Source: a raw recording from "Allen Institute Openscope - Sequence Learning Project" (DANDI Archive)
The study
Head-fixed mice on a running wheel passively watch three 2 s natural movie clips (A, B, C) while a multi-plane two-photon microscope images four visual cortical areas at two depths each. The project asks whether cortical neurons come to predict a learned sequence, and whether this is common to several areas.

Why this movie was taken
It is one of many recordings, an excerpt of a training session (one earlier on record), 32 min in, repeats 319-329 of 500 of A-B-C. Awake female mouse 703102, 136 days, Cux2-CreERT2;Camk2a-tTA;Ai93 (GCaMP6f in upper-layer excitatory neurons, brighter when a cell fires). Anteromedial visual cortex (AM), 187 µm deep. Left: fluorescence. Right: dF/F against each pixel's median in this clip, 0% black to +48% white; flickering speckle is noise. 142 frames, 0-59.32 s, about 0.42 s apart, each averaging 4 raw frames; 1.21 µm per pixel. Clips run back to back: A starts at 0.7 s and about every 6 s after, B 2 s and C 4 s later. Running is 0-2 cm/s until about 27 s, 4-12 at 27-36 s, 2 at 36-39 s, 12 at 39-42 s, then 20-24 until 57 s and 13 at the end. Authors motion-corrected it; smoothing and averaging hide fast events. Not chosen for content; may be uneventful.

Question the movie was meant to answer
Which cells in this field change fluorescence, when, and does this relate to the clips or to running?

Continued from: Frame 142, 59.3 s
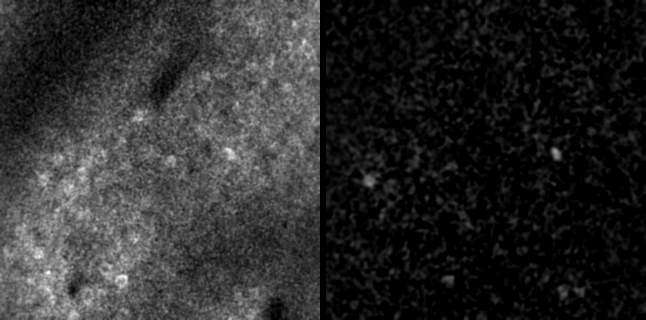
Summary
Layer 2/3 excitatory neurons in AM fire in brief, sparse bursts. Spikes let calcium in, GCaMP6f brightens, and most somata dim within about a second. On average about three cells stand out per frame, both near rest and during fast running, and about four during the change to running.

Many of them keep a place in the six-second cycle. A mid-field soma fires at the end of all ten B clips (4.6 to 58.9 s), and another at the start of all ten (2.9 to 57.2 s). A corner soma fires late in most B clips, an edge soma late in most C clips, a lower-border soma about 1 s into C, and two mid-field somata mid and late in A, less reliably. The whole field also brightens and dims with the clips, as much in vessel shadow as in tissue and with no measurable shift, so this is probably stray light from the screen.

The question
The movie largely answers it. Individual neurons change fluorescence, and a clear subset does so at fixed clip phases, far beyond what shuffled timing gives. In another recording of this mouse a week later, whose field matches well, clips came in random order: cells in matching places still fired at the end of all ten B clips and early in all six A clips, whichever clip or grey screen came before. That favours a direct visual response over one that needs the learned order, as expected from the tuning to movie segments found in AM and PM (PMC10619982). It does not exclude prediction in other cells.

Running does not set this timing, since the same cells fire near rest and at speed, and it does not recruit the population. Whether it scales responses is unresolved; in other recordings, net activity in anterior visual areas fell with running during stimuli (PMC8967903). Ten cycles, 0.42 s frames and the display limit restrict certainty.

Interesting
1. During B, neighbours take turns: the B-onset soma fades as an adjoining cell lights (33.2 to 33.7 s, 57.2 to 57.6 s), then a corner cell and the mid-field cell follow. They may be linked, or may prefer successive images. The order is fairly sure, the cause a guess. Shuffling the clip's frames, or stimulating one cell optically while recording the other, would test it.

2. Timing stays fixed while size varies. The mid-A soma is strong near rest at 8.0 s, weak at 14, 20 and 38 s, and saturated in the three A clips during fast running; the late-B soma also saturates more fully from 28.6 s on. Arousal could raise gain in some cells, but the B-onset soma already saturates near rest. Confidence is low, because trial order and the display limit also matter. Unclipped traces over all 500 repeats, modelled with running and pupil size, would test it.

3. One lower-border soma ignores clip phase: silent until 29.4 s, it then fires at 30.7, 33.2, 41.2 and 57.2 s, only after running began. It may follow running or arousal, or fire spontaneously. Confidence is low; a grey screen with running bouts would help.

